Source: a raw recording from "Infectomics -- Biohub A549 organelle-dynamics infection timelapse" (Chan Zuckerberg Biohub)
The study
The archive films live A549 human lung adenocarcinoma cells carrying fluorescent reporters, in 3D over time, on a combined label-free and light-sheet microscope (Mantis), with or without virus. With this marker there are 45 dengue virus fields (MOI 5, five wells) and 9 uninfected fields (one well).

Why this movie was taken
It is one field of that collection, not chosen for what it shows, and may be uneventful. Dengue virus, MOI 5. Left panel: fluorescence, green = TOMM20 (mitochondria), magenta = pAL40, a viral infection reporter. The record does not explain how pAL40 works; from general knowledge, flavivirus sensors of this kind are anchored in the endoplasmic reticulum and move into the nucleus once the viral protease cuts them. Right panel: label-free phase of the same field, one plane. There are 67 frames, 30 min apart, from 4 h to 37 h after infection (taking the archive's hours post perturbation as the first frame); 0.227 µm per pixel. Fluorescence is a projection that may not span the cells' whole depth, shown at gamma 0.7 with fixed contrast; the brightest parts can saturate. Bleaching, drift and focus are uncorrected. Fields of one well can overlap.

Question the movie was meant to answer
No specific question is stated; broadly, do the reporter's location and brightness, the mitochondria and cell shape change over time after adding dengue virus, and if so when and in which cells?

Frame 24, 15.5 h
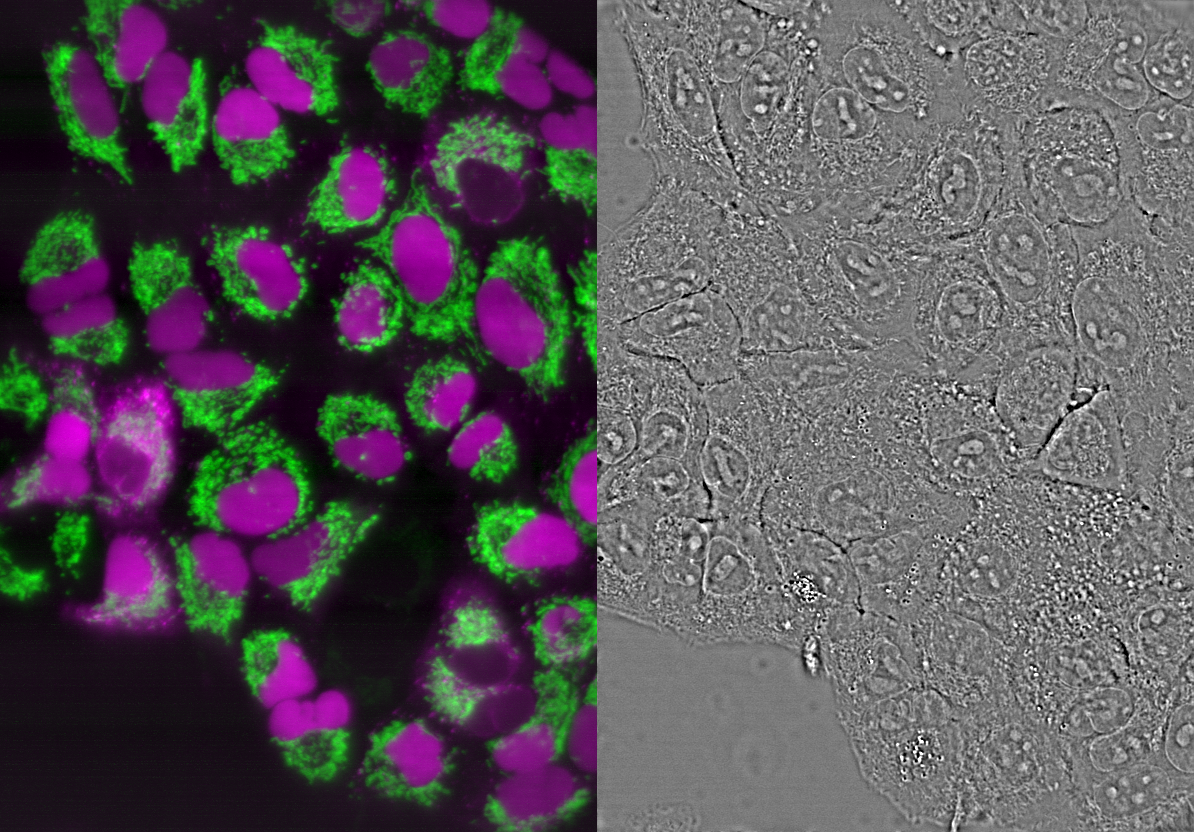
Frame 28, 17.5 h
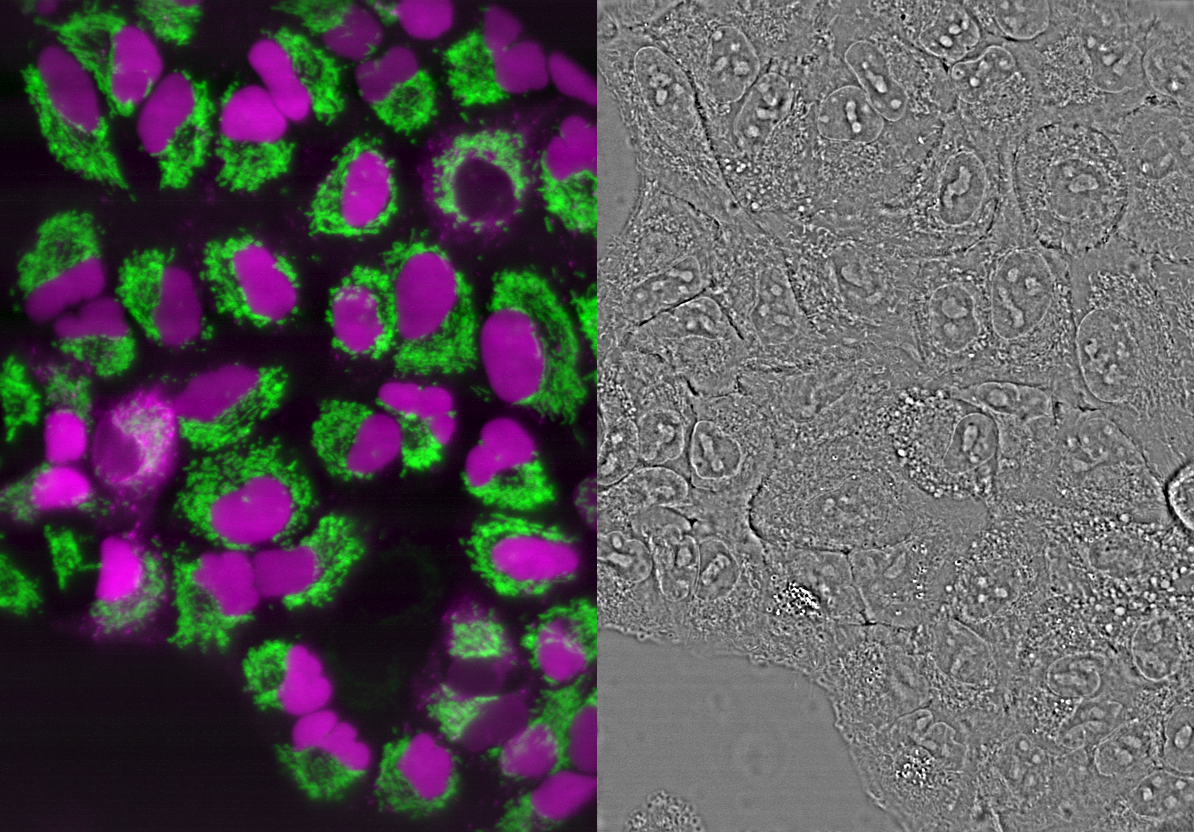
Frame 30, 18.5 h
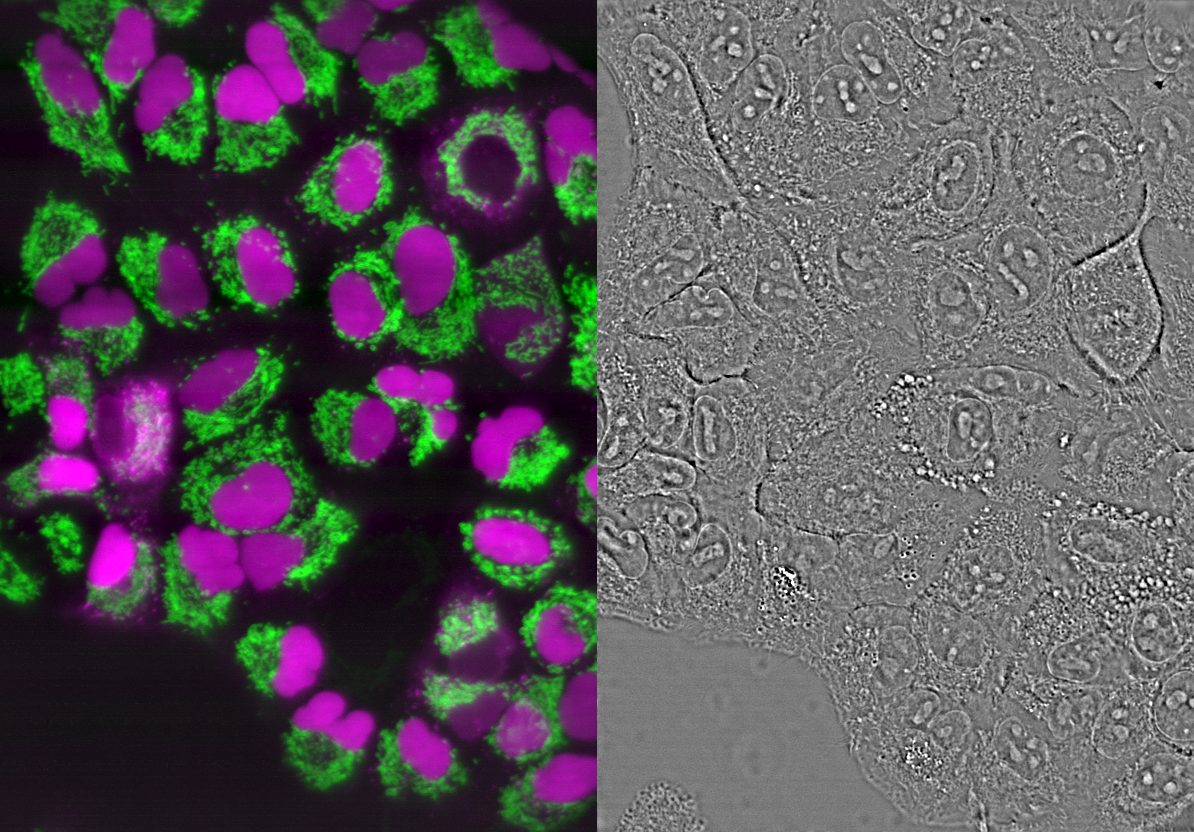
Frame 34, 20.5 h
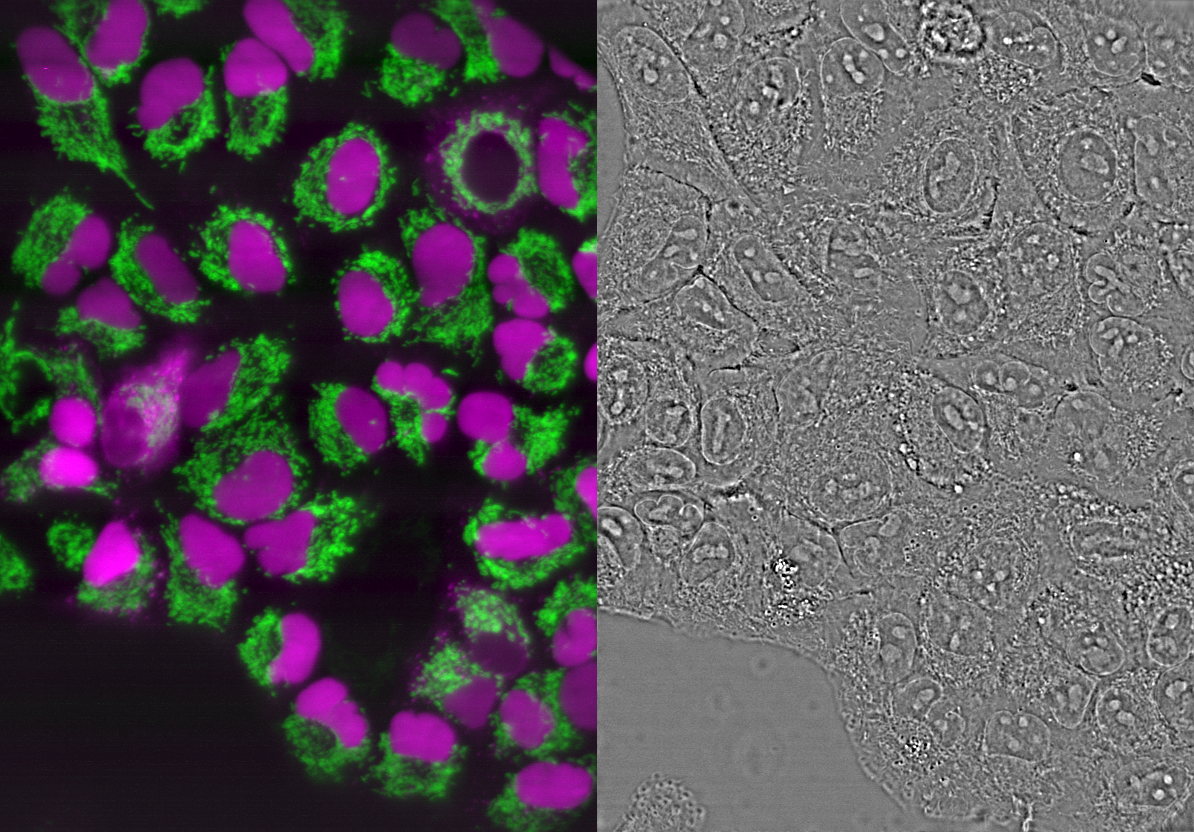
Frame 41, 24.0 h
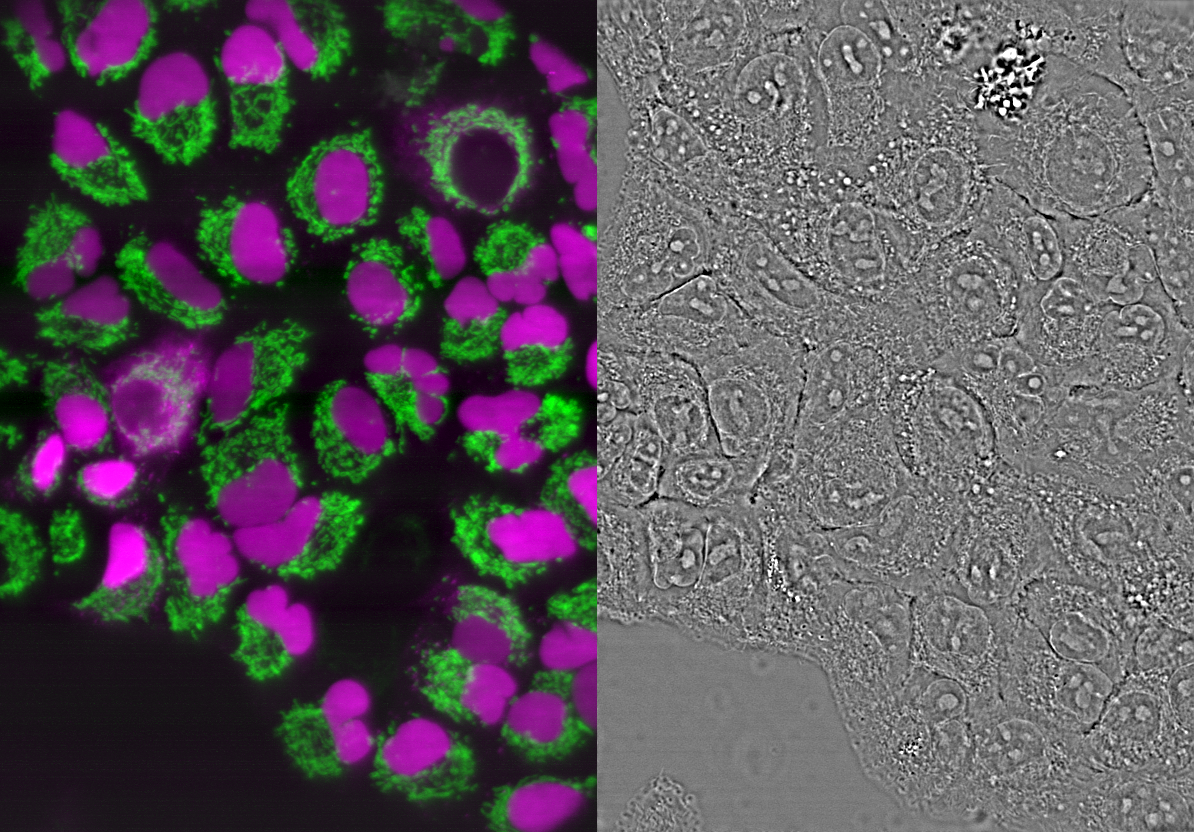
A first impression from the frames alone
Post-mitotic nuclei become multilobed around a mitochondrial core and stay so for many hours. Nuclei that are compact at 15.5 h and 19 h become lobed within 0.5-1.5 h around TOMM20-rich areas, some with a hollow centre. One central nucleus stays split into rounded lobes, with mitochondria in the clefts, to the end. The deepening after nuclear re-formation argues against missegregation alone. Inference: force from the centrosome region, soft lamina, or replication membranes beside the nucleus could drive it. Several positive lineages show it, whereas the daughters of the two holdouts look round or oval.

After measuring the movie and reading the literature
Some newly divided dengue-positive cells get lobed nuclei
After division, 10 of 36 daughter nuclei followed in dengue-treated fields became clearly lobed, often beside a ball of mitochondria, but so did 2 of 17 in uninfected fields, so a link to infection is not shown.

The test that matters came out inconclusive: clear lobing was scored in 10 of 36 daughters in four dengue-treated fields and in 2 of 17 daughters in two uninfected fields. That difference is within chance (hand approximation, one-sided p about 0.17), sisters are not independent, scoring was not blinded and all uninfected cells come from one well. Infection as the cause is therefore not shown.

The folding itself is real in the named cells. The central cell of well A3 gives two compact nuclei at frame 24. Daughter A's outline solidity falls from 0.94 to 0.68 by frame 38 and is still 0.72 at frame 66, with mitochondrial threads in the clefts. Daughter B dips, recovers to 0.93, falls to 0.74 and ends at 0.87. Two comparison nuclei in the same field stay at 0.93-0.98. One of these, by position, is itself a daughter of an earlier division, so it also shows that a positive daughter can stay smooth. The right-hand pair is round at frame 31 and indented or bilobed soon after, but its persistence was not measured.

Elsewhere clear lobing recurs in B3 (2 of 7) and B2 (2 of 5), while A4 shows only bean or notched nuclei. Smooth nuclei are the largest class, 16 of 36, in infected fields. The two late holdout divisions gave no clearly lobed daughter in four, but one pair was followed for only two hours and one daughter may be folded. An undivided cell in A3 also becomes deeply notched late, so division is not strictly required. Systematic comparison with undivided nuclei was not done.

What is seen is a nucleus folding gradually beside a mitochondrial mass, often with a dark centre. The cause is untested: there was no ER, microtubule, lamina, DNA or viral marker. A partial-depth projection could create an apparent cleft in a single nucleus; it is unlikely to explain daughter A, whose pattern lasts about 30 frames. The uninfected nucleus is visible only as a gap, which may hide lobing there.

The nearest paper opened, PMC8699624, reports doughnut-shaped viroplasms in Zika and dengue and bean-like nuclei beside them in Zika; its dengue viroplasms mature at 48 h, later than the folding here. PMC4350100 reports lobed nuclei after mitosis without virus. What is left as new is a descriptive time course, not a demonstrated viral effect. The record is silent on nuclear shape. Blind scoring of a nuclear marker against time since mitosis, in infected and uninfected wells, would decide it.

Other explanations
1) Missegregation or micronuclei: A and B are single masks at f24 and divide gradually, against it as sole cause; no DNA marker, so not excluded. About 8%. 2) Faulty envelope reassembly or microtubule misplacement without a viral compartment, as in YB-1 knockdown (PMC4350100), or nucleoporin cleavage (PMC7354628, abstract only): untested. About 7%. 3) Division not needed: a large undivided cell in A3 (about x 260, y 480) becomes deeply notched by f59-67, which counts against a strict mitotic requirement. 4) Imaging: the projection may omit part of the cell depth, so a lobe out of range could look like a cleft, and lobes at different depths may overlap. This could produce individual shapes. It is unlikely to make A's pattern, stable over about 30 frames, while N1 and N2 stay smooth. Gamma and threshold change outlines but act equally on the neighbours; different contrast in uninfected cells may undercount lobing there.

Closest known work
PMC8699624 (opened at passages), nearest: ZIKV, and DENV-2 more slowly, form toroidal juxtanuclear ER viroplasms with microtubules at the core; the nucleus is described as bean-like beside the viroplasm for ZIKV. Same: a hollow-looking juxtanuclear body in a nuclear concavity. Differs: no multilobing after mitosis in the passages read. Left as new: the time course of folding after division in individual dengue-treated A549 cells, as description only. PMC4350100 (opened at passages): lobulated G1 nuclei after YB-1 knockdown, fewer with low nocodazole; no virus. PMC10754076 (opened at passages): flavivirus perinuclear main replication compartments, movement microtubule-independent; no nuclear lobing in the passages read. Abstract only: PMC3447744 (HCMV, kidney-shaped nucleus), PMC13761373 (blebs within 12 h of mitosis), PMC13517270 (ZIKV NS3 compartment).

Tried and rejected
Rejected: solidity of touching pairs (components of about 4,000-6,400 px are merged nuclei); solidity of all single-size objects as a frequency (11%, 17%, 9%, 18% below 0.88 in A3, B3, A4, B2), because cells recur across frames, merges remain and uninfected nuclei cannot be masked likewise. Not done: viewing the zoomed phase of uninfected cases and the a check overlays (picture limit); blinded scoring; a systematic count of undivided nuclei; the two other uninfected fields (limit of 5 movies). Withdrawn from my first report: N2 as an unrelated interphase neighbour, A4 as a clear repeat, interphase nuclei as generally resistant, and infection as the favoured cause.

